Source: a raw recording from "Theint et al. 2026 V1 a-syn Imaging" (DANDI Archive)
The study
Lewy body dementias involve alpha-synuclein aggregates in cortical neurons and impaired visual perception. The authors inject primary visual cortex (V1) of Thy1-jRGECO1a mice with alpha-synuclein pre-formed fibrils, which seed aggregates, or a control solution, and image the awake mice through a cranial window over the following months.

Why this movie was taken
It is one of many recordings, across mice and months, of neuronal activity with or without visual stimulation. Here the head-fixed mouse faces a black screen 5 months after injection; the file does not say which injection it got. Upper layers of V1 are filmed; depth is not given. The red calcium indicator jRGECO1a brightens in neurons and their processes when they fire; it does not show aggregates. Left: fluorescence. Right: same field, rise above each pixel's 30th percentile in this clip (black 0%, white +95%); faint flickering grain is photon noise. Pixels 1.1 µm, each panel about 410 µm wide. The clip is 59.6 s from a roughly 5 min recording, 0.4 s per frame (4 raw frames averaged, so brief events are blurred). Frames were rigidly aligned; motion in depth remains, and bleaching is not corrected. The clip was not chosen for its content.

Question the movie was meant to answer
Without visual stimulation, which cells are active, how often and how strongly, and is activity shared between cells?

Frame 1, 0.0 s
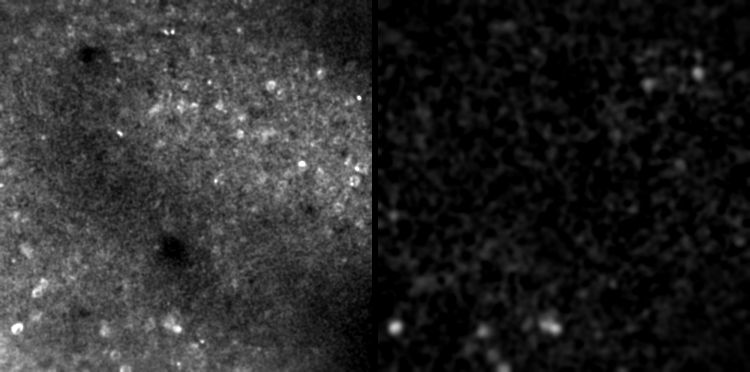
This is upper-layer V1 of an awake mouse, where the Thy1 promoter drives jRGECO1a mainly in excitatory pyramidal neurons. Spikes open voltage-gated calcium channels; calcium binds the sensor, which brightens quickly and dims again over a few tenths of a second (half-decay 110-180 ms in V1 of anaesthetised Thy1-jRGECO1a mice, PMC6181368), so one transient can span a frame or two beyond its spikes, and longer signals imply further firing. Some somata appear as rings because the sensor is largely kept out of the nucleus, and the haze between them is neuropil, unresolved dendrites and axons. The dark round gaps are probably vessels descending through the cortex, and the broad dim band a surface vessel's shadow. Steadily bright compact spots need not be active cells: in these lines the sensor also collects in lysosomes (PMC6181368), and resting calcium, sensor level or autofluorescence could add.

With a black screen, firing should reflect recurrent input and behavioural state more than patterned vision. The clip can show how sparse and shared that firing is, but not aggregates or the effect of fibrils.

Activity is now sparse. A handful of soma-sized sources sit above their own baselines: several on the lower side of the dim band, including a strong isolated cell and a close pair, and two on the opposite side. Neuropil is near baseline, arguing against a field-wide surge. Their simultaneous elevation hints at shared drive, but one frame cannot separate onset from decay.

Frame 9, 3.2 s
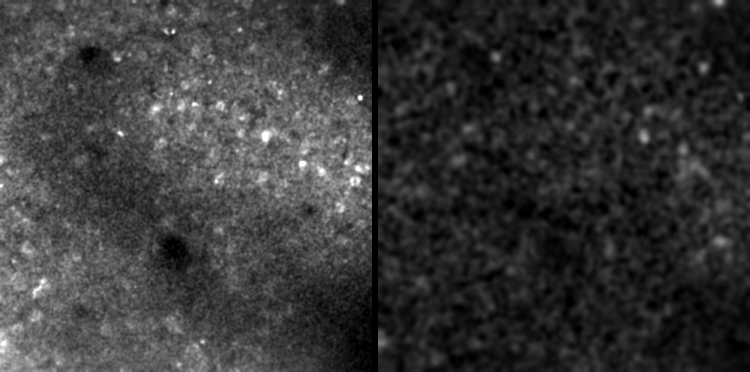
The early group does not stay active together: its cells follow different time courses, which weakens the earlier hint of shared drive. The isolated cell falls to near baseline within 0.4 s while a neighbour nearer the close pair brightens; the pair dims by 1.2 s, rises again at 1.6 s and is quiet by 2.8 s. Across the dim band, one cell peaks at 0.8 s, and another near the field edge fires at 1.6 and 2.8 s. This turnover fits sparse firing by changing subsets, probably through recurrent input. The isolated cell's quick drop is what this fast-decaying sensor should show once spiking stops.

Neuropil lifts twice. At 1.6 s it rises by about 13% on the lower side, with the pair and a neighbour, and is back near baseline by 2.4 s. By 3.2 s it is raised by about 9% across the whole field while somatic signals are only weak to moderate and scattered. That could be brief, broad local input with little local spiking, but cell outlines differ from their usual appearance between 2.0 and 3.2 s, so a depth shift probably contributes.

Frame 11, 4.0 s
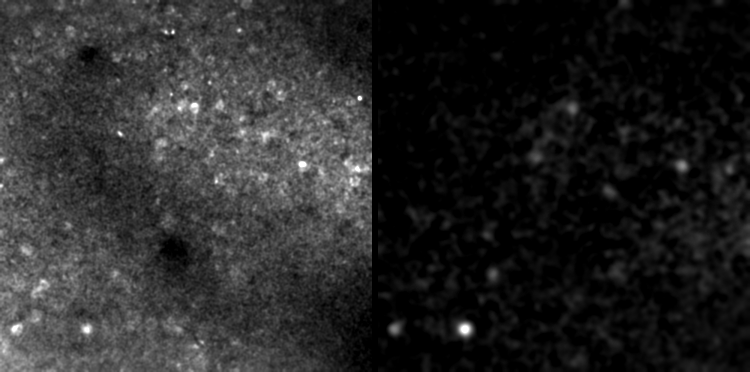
Two neurons on opposite sides of the dim band produce strong calcium transients between 3.2 and 3.6 s, so the lull ends with single-cell activity rather than a population surge. Their courses then diverge. The cell across the band, at or beside a steadily bright spot, has dropped to less than half by 4.0 s, as expected if its spikes have ended and the sensor is decaying. The lower cell stays strongly bright, and a second soma on its side of the band, the isolated cell of the first frame, rises. Because the sensor would lose most of its signal in 0.4 s, the lower cell's persistence fits a burst or continued firing. Their joint onset could be shared input or coincidence within one 0.4 s bin.

The broad neuropil lift of 3.2 s drains away at the same time: at 3.6 s it survives mainly on the lower side, and by 4.0 s the field is at or slightly below baseline while the lower cell stays bright. Part of this could be reduced local input, but cell outlines also return to their usual appearance by 4.0 s, so refocusing probably adds to the dimming.

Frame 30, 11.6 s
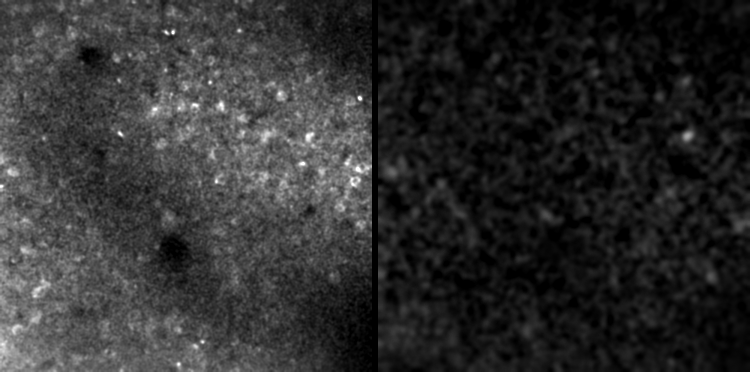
A single neuron across the dim band now dominates activity. It sits at or beside the steadily bright spot, so it is probably the cell that fired near 3.6 s. Near baseline at 6.0 s, it is raised at 6.4 s, at the top of the display scale for most of 7.2 to 8.8 s, still strong at 9.2 s and quiet by 10.4 s. About 3 s of signal far outlasts the sensor's decay, so it must have fired repeatedly. Its neighbours do not rise with it and the neuropil only returns to baseline, arguing against a population event. The earlier lower cell is quiet by 5.2 s. After the burst, activity passes to others: one soma across the band fires strongly but briefly at 10.8 s, and at 11.6 s a different soma about 35 µm from the dominant cell is moderately raised.

Just before the burst, at 6.0 s, diffuse signal falls by about 15% over the whole field. Most cell outlines and compact spots keep their appearance, so reduced neuropil activity explains this at least as well as a depth shift. Outlines are normal when the dominant cell falls silent, supporting a real end to its firing.

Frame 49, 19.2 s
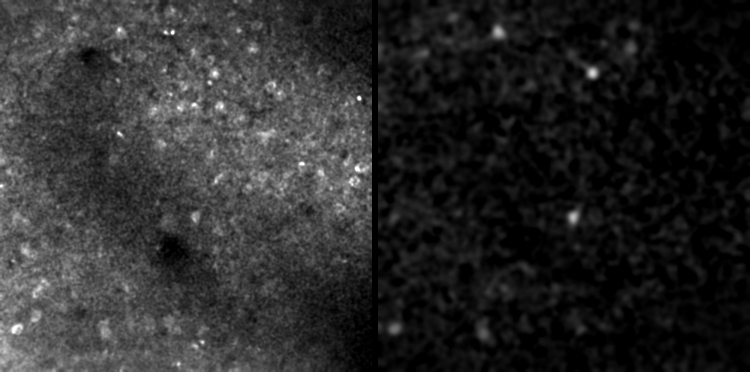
V1 passes through another lull and then into a bout of near-coincident firing. One neuron across the dim band fires at 12.8 s, and the soma near the earlier dominant cell fires strongly at 13.2 s; both are near baseline by 14.4 s. At 16.0 s three lower-side sources, one of the close pair, the isolated cell and another soma by the field edge, jump within 0.4 s to the top of the display scale. Neuropil rises with them, by about 14% on the lower side and 7% across the band. The cell at or beside the steadily bright spot, more than 200 µm from any of them, rises in the same frame and peaks at 16.4 s, when the isolated cell is still strong. Only the bright-spot cell and weaker somata remain at 16.8 s, and it is quiet by 18.0 s.

Cell outlines stay close to normal, so this looks like real shared drive, recurrent or tied to behavioural state, although one bout could still be chance. At 19.2 s a different set leads: two somata across the band and one beside the large vessel gap. Neuropil also rises slightly at 18.0 s, when few somata are strong, so it does not simply track somatic firing.

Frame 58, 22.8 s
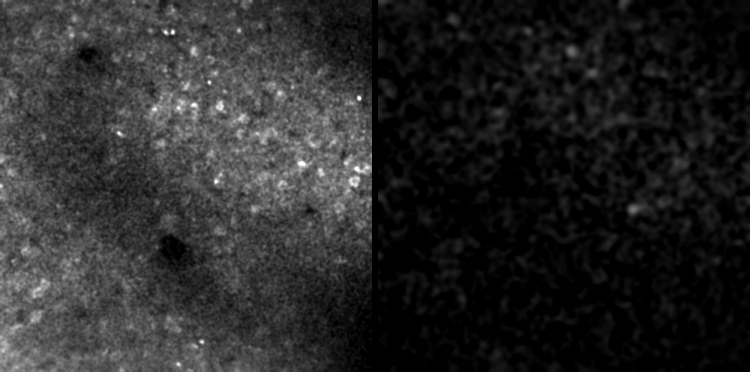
V1 briefly shifts from scattered single-cell firing toward something more shared, then goes quiet. The 19.2 s leaders have faded by 20.0 s, while the isolated lower-side cell stays moderately raised until 20.4 s and one cell across the band is modestly raised from 20.0 to 20.8 s. At 20.8 s several somata near the large vessel gap and across the band rise, with a modest, broad neuropil increase of about 4%. Outlines stay normal, so this is probably weak shared drive, recurrent or state-dependent, rather than focus.

The rise recruits only single cells strongly. The soma near the gap reaches the top of the display scale at 21.2 s and has roughly halved by 21.6 s, when another cell across the band fires strongly, its elongated signal possibly including a proximal dendrite or neighbour. Both are near baseline at 22.4 s, when a different cell leads, itself weak by 22.8 s.

The isolated lower-side cell's outline fades after 20.4 s, probably because its firing ends. By 22.8 s neuropil is at baseline and the tissue looks undisturbed, so this lull is probably real.

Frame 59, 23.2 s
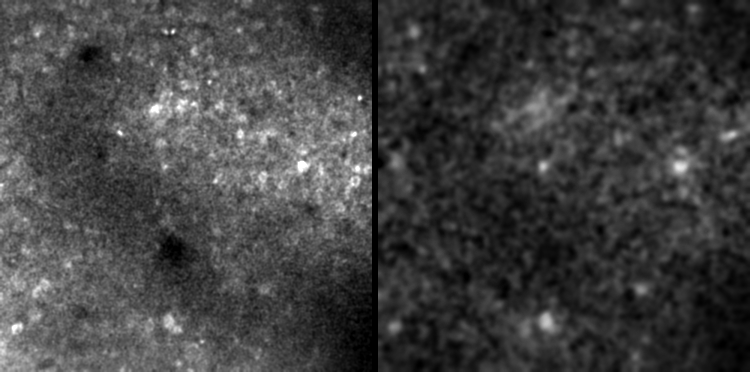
V1 leaves the lull with the most widespread rise so far. Within 0.4 s, separated somata on both sides of the dim band brighten together while neuropil lifts by about 15% across the field. The strongest is at or beside the steadily bright spot, the neuron that dominated near 8 s and joined the 16.0 s bout, so this cell fires repeatedly. A member of the lower-side pair, also active at 16.0 s, is nearly as strong, with a dimmer partner; a smaller source lies nearer the band, and the isolated lower-side cell is moderately raised. Across the band, a diffuse patch tens of micrometres wide also rises, perhaps dendrites and axons receiving local input. The cell leading at 22.8 s has faded.

Shared recurrent or state-dependent input could explain this, and the return of cells from the earlier bout favours it. A depth shift is a partial rival: cell outlines change more than usual, and a bright ring-shaped cell across the band loses its outline. Some of the broad lift is therefore probably focus; the strong focal rises are better candidates for spiking. If the animal moved, movement could both drive the cells and shift the tissue.

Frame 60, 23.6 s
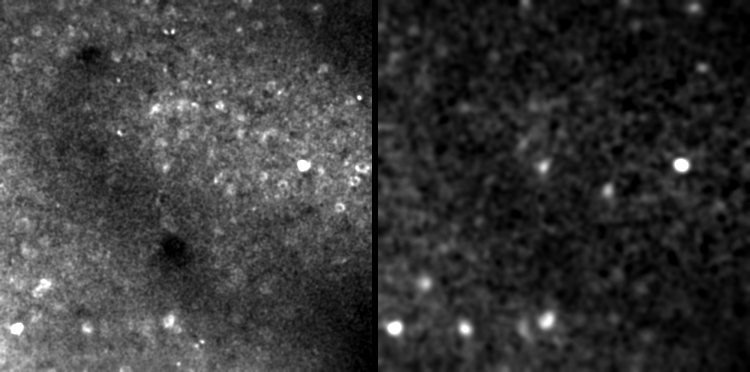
The shared rise resolves into strong firing in a small, scattered set of neurons. The cell at or beside the steadily bright spot climbs past the top of the display scale, and so does the isolated lower-side cell near the field edge that was only moderately raised at 23.2 s. Another lower-side cell joins almost as strongly and a fourth somewhat less, while the pair member and the small source nearer the band grow further. Across the band, one further soma rises moderately. Such growth fits continued or burst firing with calcium summing in the somata.

Neuropil divides as this happens. Across the band it falls from about 17% to 7% above baseline and the diffuse patch largely fades, but on the lower side, where most of the newly active cells lie, it stays about 14% up, as expected if local dendrites and axons are active with them. Ring-shaped cells regain their outlines with little rise above baseline, so refocusing alone poorly explains the strongest signals. The bright-spot cell, the isolated cell and the pair member were also the leaders at 16.0-16.4 s, which makes shared recurrent or state-dependent drive more likely than chance overlap.

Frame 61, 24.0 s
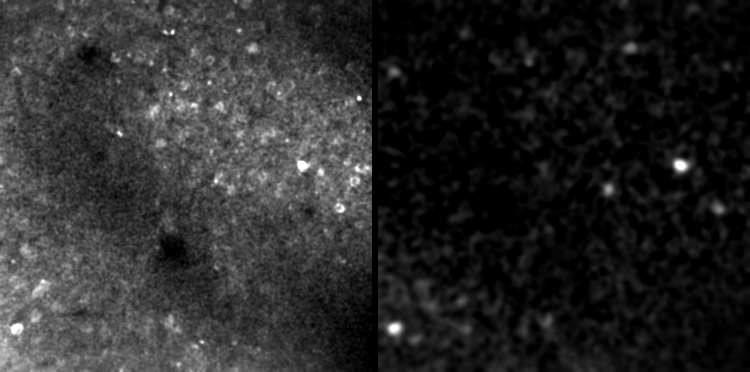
The near-coincident episode ends within 0.4 s for most cells, leaving calcium clearly high in only two widely separated neurons: the cell at or beside the steadily bright spot and the isolated lower-side soma near the field edge. Both remain close to the top of the display scale, and this sensor loses much of its signal in 0.4 s, so they must have kept firing longer than the rest. The moderate soma across the band also persists, slightly weaker, and a ring-shaped cell further across rises moderately.

The other lower-side cells and the small source nearer the band fall to a third or less of their peaks. That is the decay expected in Thy1-jRGECO1a neurons once spiking stops (PMC6181368), so it needs no focus change. Neuropil returns to baseline across the band and nearly so on the lower side. Cell outlines look normal, so the tissue is back at its usual depth with two members of the group still active. This supports the 23.6 s reading: the cells really did fire close together, but their bursts lasted different times.

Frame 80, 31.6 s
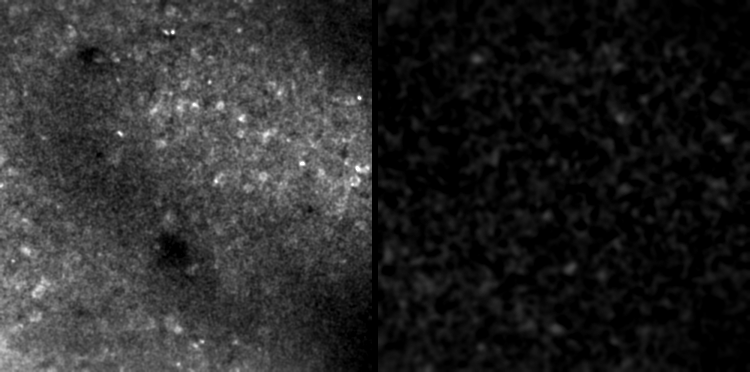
V1 settles into a quieter period. The two strong neurons fade step by step and are near baseline by 25.2 s, so their firing has ended. The lower-side one also loses its bright outline and does not regain it although the tissue looks undisturbed, which supports real firing near 24.0 s.

Across the dim band, neuropil rises by about 5% at 28.0 s with a few weakly raised somata. Outlines stay normal, so brief local input is a better explanation than focus. The cell at or beside the steadily bright spot is moderately raised at 26.0 s and again at 29.2 s. At 29.2 s a neighbour only about 15 µm away begins to rise; it becomes the stronger of the two at 29.6 and 30.0 s, when the bright-spot cell is already at baseline. The two are therefore separate cells whose firing is adjacent in time, a small hand-over within a local group. The neighbour is fading by 30.4 s. By 31.6 s only faint, scattered signals remain, so the 23.6 s episode did not start sustained population activity.

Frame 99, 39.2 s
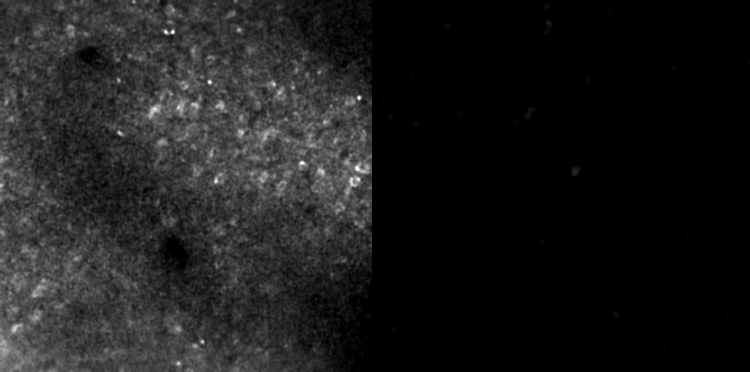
V1 returns to sparse firing that passes between cells, then its signal falls across the field. At 32.8 s several somata on both sides of the dim band rise modestly with a 4% neuropil lift, a possible brief shared input, since outlines do not change. By 34.0 s most have faded and a lower-side cell near the field edge leads. One neuron across the band, modestly raised at 32.8 s and near baseline at 34.0 s, then fires strongly at 35.2 s alongside a second about 45 µm away. This suggests separate bouts of spiking and, for the pair, local shared input or coincidence. Both are quiet by 36.8 s, when the lone active cell is the one near the large vessel gap that fired at 21.2 s.

From 38.8 s diffuse signal drops by about 15% everywhere, and at 39.2 s almost nothing is above baseline. Cell outlines are kept and compact spots lose far less than the haze, so a depth shift, or dimmer illumination, explains this less well than a real fall in neuropil calcium, perhaps from a change of behavioural state. The cause is not reported here, and weak firing could continue unseen, so this frame does not establish that V1 went silent.

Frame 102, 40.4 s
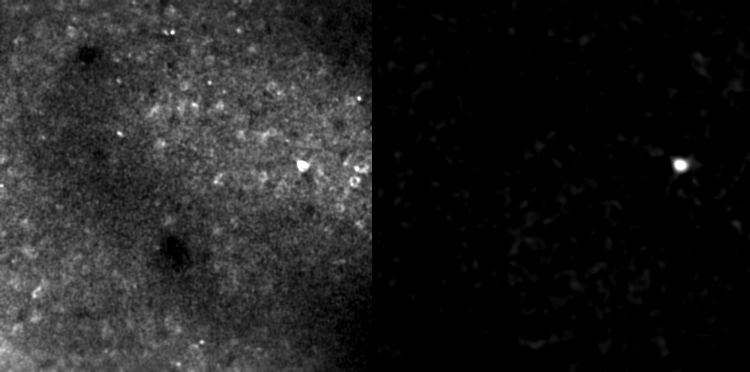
V1 comes out of the field-wide dip with one neuron firing hard. The cell at or beside the steadily bright spot, probably the one that dominated near 8 s and 23.6 s, is near baseline at 39.6 s, exceeds the display range by 40.0 s and remains there at 40.4 s. Its compact spot expands to a filled soma-sized signal, as expected if a burst or sustained spiking floods the cell body with calcium; faint extensions may be proximal dendrites.

At 40.0 s two somata roughly 75 and 90 µm away rise weakly as the neuropil recovers, but both fade by 40.4 s while the dominant cell persists. Brief shared input is possible, but its strong firing is largely private.

The haze, about 15% down until 39.6 s, recovers most of the way within 0.4 s but stays slightly below baseline. Outlines are the same before and after, so returning activity in dendrites and axons could explain the recovery, perhaps the same drive that started the burst. The unchanged outlines also mean that focus poorly explains this cell's surge.

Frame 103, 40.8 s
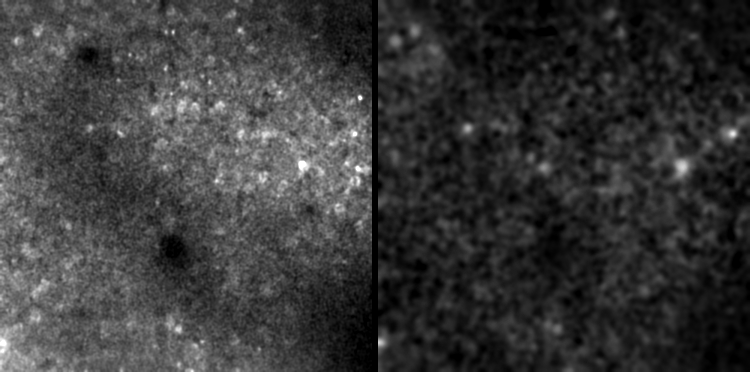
The dominant neuron's calcium starts to fall as activity elsewhere becomes more widespread. Its soma shrinks from the overfilled signal of 40.4 s to a smaller, still clearly raised core, and the faint extensions are lost. This fits spiking that has slowed or stopped, with calcium being cleared, but the clipped peak hides how far it dropped.

Meanwhile a compact source about 65 µm away rises to similar strength, two weaker ones appear nearer the dim band, and others lift near the opposite field edges. Neuropil, at or below baseline a moment ago, rises modestly almost everywhere. Shared recurrent or state-dependent input could do this, as suggested at 23.2 s.

However, the ring-shaped cells near the dominant neuron lose their outlines, a steadily bright pair dims and different compact spots come into view, so the tissue has probably moved in depth. That could create some of the new sources, add to the neuropil lift and exaggerate the dominant cell's fall, making this weak evidence for a population event.

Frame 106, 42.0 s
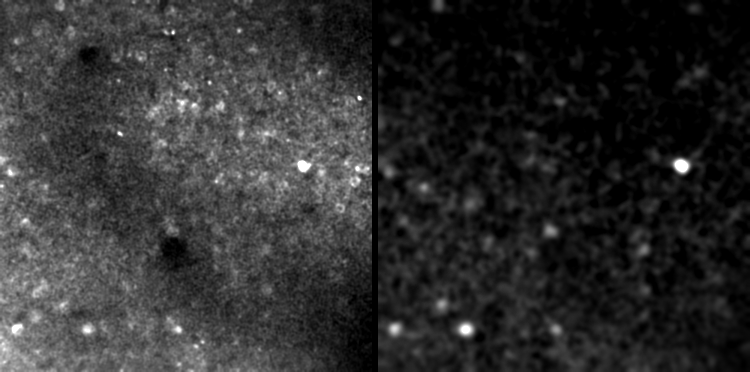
V1 passes into another bout of near-coincident but selective firing. Of the weak sources at 40.8 s, only one nearer the dim band grows, peaking at 41.2 s and much weaker by 42.0 s, a brief event. At 41.6 s two lower-side somata about 80 µm apart become very bright within 0.4 s, as the neuron at or beside the steadily bright spot, 300 µm or more away, surges again. By 42.0 s one lower-side cell has dimmed somewhat, while its partner and the dominant neuron stay strong, and weaker somata appear on the lower side and beside the large vessel gap.

These are largely the cells of the 23.6 s bout: both lower-side somata, the dominant neuron, the source nearer the band and, more weakly, the lower pair. The return of the same distant cells points to a loosely recurring ensemble under shared recurrent or state-dependent drive, rather than chance. Neuropil supports this in part: it stays about 10% up on the lower side through 42.0 s, while across the band it returns to baseline. Cell outlines are clearly abnormal at 41.2 and 41.6 s and close to normal at 42.0 s, so focus distorts the early frames, but the strongest cells remain bright once it recovers. The dominant cell's rebound suggests renewed spiking, or that its 40.8 s fall was largely defocus.

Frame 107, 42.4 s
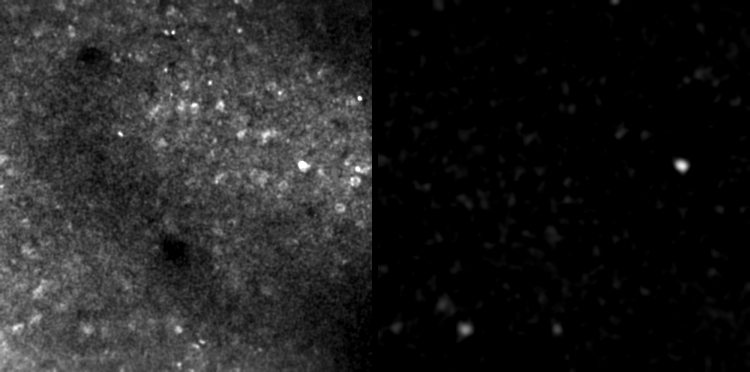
The bout of overlapping firing winds down without recruiting more cells. The neuron at or beside the steadily bright spot stays the most active but has dropped from its peak. Its brightest lower-side partner falls to roughly half or less of its displayed rise, and the lower-side cell that began dimming earlier is now only faintly raised. This order fits spiking that has slowed or stopped in each cell at a different time, with calcium and sensor decay leaving a residual signal. One weaker lower-side soma stays slightly raised, while the one beside the large vessel gap sinks almost to baseline.

Neuropil falls with them, from about 10% above baseline on the lower side to about 7% below, and across the band to 9% below. Cell outlines look normal, so the tissue is back at its usual depth. Some of the step may be the last of the refocusing, but a real fall in local input as the ensemble stops is the simpler reading. The decays are no steeper than this sensor normally shows, so most of these cells probably did stop firing.

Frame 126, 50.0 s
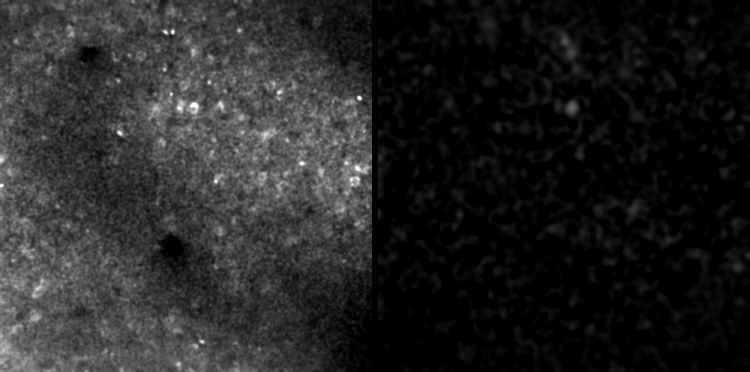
V1 ends the bout, then shifts from one repeatedly firing neuron to weaker activity that passes between cells. The neuron at or beside the steadily bright spot falls to baseline by 43.6 s, is rising again at 44.0 s, peaks at 44.4 s and stays clearly raised until 46.0 s before fading. Two seconds of signal needs repeated spiking, not one burst. It starts while diffuse signal is about 12% below baseline, so this neuron can fire hard when the surrounding neuropil is low. A diffuse source beside the dim band rises at 44.4-44.8 s, and the cell that fired hard at 35.2 s joins moderately from 45.2 to 46.0 s.

As the dominant cell fades, neuropil lifts by about 6% on the lower side and within the band at 46.4 s, with little strong somatic firing and normal outlines, so local input to dendrites and axons is a likely cause; it is gone by 47.2 s.

One soma near a large vessel gap is raised at 47.6 s, fires strongly at 48.0 s and is weaker at 48.8 s, when another across the band is active. Both are quiet by 50.0 s, when the cell that fired at 35.2 and 46.0 s rises modestly. This handover suggests changing subsets rather than a lasting ensemble.

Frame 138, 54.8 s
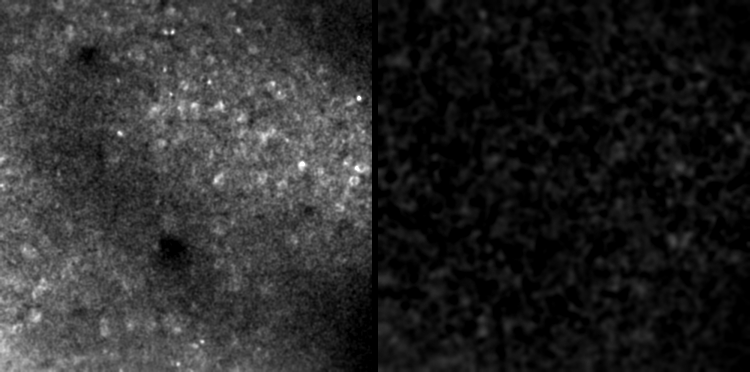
V1 keeps handing sparse activity from one small set of neurons to another, then enters a lull. The cell last active at 50.0 s is quiet by 50.8 s, when the cell probably responsible for the repeated large bursts rises modestly with weak, broad neuropil. Two somata about 30 µm apart beside a large vessel gap brighten at 51.6 s and fade by 52.4 s, when a single soma on the gap's other side fires strongly. Its filled, compact signal fits a short burst raising somatic calcium; it falls to about a quarter in 0.4 s, the decay expected of this sensor once spikes stop, and is near baseline by 53.2 s. The repeat burster rises modestly again at 52.0-52.4 s, which may be overlap by chance.

Neuropil lifts by only about 3% across the band at 53.2 s without strong somatic firing, perhaps from local input. A lone soma inside the band follows at 54.0 s; by 54.8 s almost nothing stands out. Cell outlines stay normal throughout, so focus does not explain the strong transient, its rapid loss or the lull.

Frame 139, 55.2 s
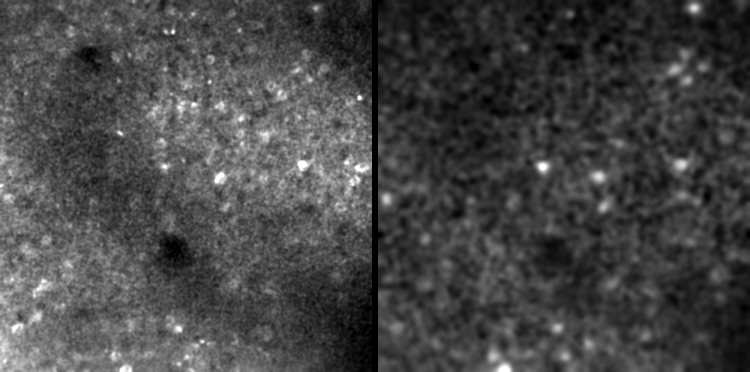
V1 breaks out of the lull with the most widespread rise in the clip so far. Within 0.4 s, scattered somata on both sides of the dim band brighten while neuropil lifts by about 18% almost everywhere, most on the lower side. The strongest are a lower-side soma at the field edge and the compact cell bordering the band that also joined the 23.6 and 41.6 s bouts. The repeat burster at or beside the steadily bright spot joins them, as do the isolated lower-side cell, moderately, and a cell about 65 µm from the border cell, whose ring-like outline becomes a filled, brighter soma. A cluster of several weaker somata also rises together near the far corner across the band. Recurrent or state-dependent input reaching many cells could produce this, with spiking strongest in a few, partly in cells that have fired together before.

However, cell outlines change clearly, as at 23.2 s, so a depth shift probably adds to the neuropil lift and the weaker sources. Filling of the ring could likewise be focus. The strongest somata are better candidates for spiking, but persistence is needed to confirm it. A movement of the animal could both drive the cells and shift the tissue.

